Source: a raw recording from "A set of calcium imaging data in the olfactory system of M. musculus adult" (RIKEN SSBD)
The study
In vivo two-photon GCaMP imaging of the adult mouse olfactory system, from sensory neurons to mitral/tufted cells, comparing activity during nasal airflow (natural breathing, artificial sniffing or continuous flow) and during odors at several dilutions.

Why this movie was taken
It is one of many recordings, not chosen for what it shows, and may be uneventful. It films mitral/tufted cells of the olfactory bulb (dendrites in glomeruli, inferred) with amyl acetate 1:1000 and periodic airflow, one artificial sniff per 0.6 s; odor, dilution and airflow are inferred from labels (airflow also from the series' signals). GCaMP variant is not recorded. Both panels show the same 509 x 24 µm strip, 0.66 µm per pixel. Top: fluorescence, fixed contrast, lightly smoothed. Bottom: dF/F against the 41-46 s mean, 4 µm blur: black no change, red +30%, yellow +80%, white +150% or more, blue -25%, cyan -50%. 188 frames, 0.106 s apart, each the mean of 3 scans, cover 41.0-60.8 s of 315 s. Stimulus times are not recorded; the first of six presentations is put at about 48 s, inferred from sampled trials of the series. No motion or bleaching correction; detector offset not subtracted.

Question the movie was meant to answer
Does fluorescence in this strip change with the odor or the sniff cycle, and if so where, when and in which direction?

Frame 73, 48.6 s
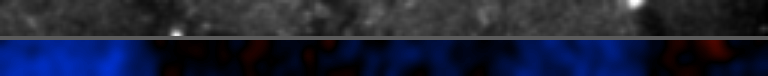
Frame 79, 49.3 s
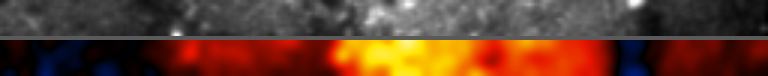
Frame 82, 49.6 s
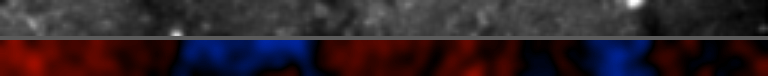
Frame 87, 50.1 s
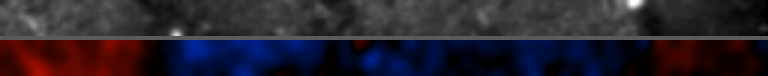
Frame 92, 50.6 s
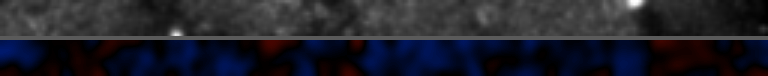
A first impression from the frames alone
Domains locked together by airflow separate in time during the surge. Frames: the middle, large-profile and end domains cycle with airflow at nearly the same phase (about 0.02 s apart in the notes). In the surge they split. At 48.8 s the middle domain is already strongly raised and the end segment is climbing from its trough, but the large-profile and small-profile domains are still below their means. The large-profile domain joins at about 48.9 s and the small-profile segment at about 49.1 s. Knowledge: glomerular onset latency within a sniff can carry odor identity and strength. Inference: airflow latency does not predict odor latency, so the stagger probably comes from odor-specific receptor drive or inhibition, not from fixed arrival or sensor delays. One event sampled at 0.106 s limits the precision.

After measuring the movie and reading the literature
One glomerulus-like region leads the odor response
In the one odor response filmed, two of three neighboring regions of a mouse olfactory bulb lit up about 0.07 to 0.10 s after the region that led, while the third's delay is uncertain; timing differences of this kind between glomeruli are already known.

What cannot be tested comes first. This file contains one odor response, no second movie, and no sniff or valve record. Whether the order repeats, whether it is specific to this odor, and what causes it are all untested.

Three of four domains follow the 0.6 s artificial sniff nearly in unison, their fitted peaks within 12 ms before the surge. The small-profile domain has a weak rhythm at another phase and does not belong to that set.

At about 48.8 s a single large transient occurs, inferred to be the first odorized sniff. The middle domain is up 58% while large and small are still below their means. Large reaches half its peak 67-88 ms after middle and small 97-103 ms after, however the sniff rhythm is handled. The end domain's lag ranges from 7 to 93 ms with that choice, so I do not claim it. Thus 2 of 3 followers lag, and only large both lags and was locked to middle before. In 22 ordinary cycles large never lagged middle by more than 34 ms.

The movie averages three scans per frame. Simulation shows this cannot create a lag from identical signals, but a true 80 ms may read as 53-103 ms. The large-small order, and hence the reader's four-step stagger, is unresolved. The end domain's early 'climb' is mostly its ordinary sniff upstroke.

Artefacts are unlikely: latency steps at domain borders, and motion, clipping, gamma and row position do not remove it. Response size through any fixed curve cannot explain it. Between frames 76 and 78 middle slips by 7% of its peak while large rises by 45% of its own. A slower rise from a common onset gives at most 57 ms in the shapes tried, less than large or small shows but enough for end. Followers also decay 20-48 ms earlier than middle, so they are shorter responses, not delayed copies.

The likeliest cause, by inference, is glomerulus-specific odor drive. Later odor arrival at some receptors and early inhibition remain possible. A dip in large at frame 75 hints at inhibition, but it is one frame and its raw value lies within the normal same-phase range.

The nearest opened paper reports glomerulus- and odorant-specific onset latencies in input to mitral/tufted tufts, matched in their calcium. Juxtaglomerular onsets and early strong glomeruli with suppressed late ones are also in print. What remains is a comparison with the airflow rhythm, in one event, secure for one domain pair, and the likely source paper (Iwata et al. 2017, known only from a citation) could not be read. The finding is ordinary in kind and reduced in extent.

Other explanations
1. Early inhibition delays followers, as a contributor; about 25%. For: the large domain's dip at frame 75 and published suppression of M/T cells of late glomeruli. Against: one frame, raw value within same-phase range, no dip in end (+0.10), and a glutamate-imaging paper saw no evidence for widespread surround inhibition. Untested.
2. Odor reaches some receptors or epithelial regions later, or concentration ramps in the nose; about 25%. A shared airflow phase does not exclude it, so the reader's 'not fixed arrival' goes too far. Untested.
3. Same onset but slower rise, or dynamic indicator effects; about 20% overall. Simulation yields up to 57 ms: enough for end, short of large and small in the shapes tried.
4. Frame averaging and interpolation: cannot create a lag from identical waveforms in simulation, but change its size by up to about 27-33 ms for true lags of 60-80 ms. Under 5% as the whole cause for large and small.
5. Scan delay, under 2%: phase runs 13-26 ms down the rows, implying the long axis is scanned fast (inference).
6. Motion, clipping, display: under 2%.
7. Chance sniff jitter, under 5% for large: 0 of 22 cycles. For small it was not tested.
Percentages overlap because causes can combine.

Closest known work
Nearest: PMC8059884 (passages opened). Glutamate input onto M/T tufts has glomerulus- and odorant-specific inhalation-linked onset latency, and M/T calcium keeps the same relative differences. Same: latency differences between glomerular M/T tufts. Differs: no per-glomerulus comparison with an airflow-only rhythm in the passages read. That comparison, in one event and securely for one domain pair, is all that is left, and the unread 2017 paper may contain it.
PMC6397951 (passages opened): juxtaglomerular calcium onsets, ~150 ms spread overall, much narrower within a glomerulus. Differs: cell type.
PMC12236928 (passages opened): latency-ranked glomeruli, stronger responses earlier, M/T cells of late glomeruli initially inhibited. Differs: identified daughter cells.
PMC6597857 (passages opened): artificial inhalation, diverse M/T latencies, clean-air responses uncommon (9.5% of superficial tufted cells, no mitral cells). Differs: 0.25 Hz.
PMC7378796 (passages opened): sniff-locked M/T calcium signals and odor-evoked phase advance in putative mitral cells. Differs: single cells.
PMC7073388 (passages opened): homologous glomeruli share onset latency but differ in respiration-locked amplitude.
Iwata et al. 2017: not available, not read.

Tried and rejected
Fixed-curve amplitude, threshold or saturation effect: rejected.
Pure shifted copy of the middle response: over frames 73-77 it fits end and small about as well as noise (rms 0.035 and 0.044 against 0.029 and 0.038) but not large (0.081 against 0.035); over frames 73-82 it fails for 3 of 3 (rms 0.11-0.19). My first report misdescribed the short-window fits and called the decays nearly coincident; followers in fact pass half-decay 20-48 ms earlier.
Equal 80-100 ms lag in all three followers: withdrawn for end, whose lag is 7-93 ms depending on the sniff correction.
Four-step order and large-before-small: not resolved at this sampling.
Small domain as airflow-locked: rejected.
Motion, clipping, gamma, scan direction: rejected.

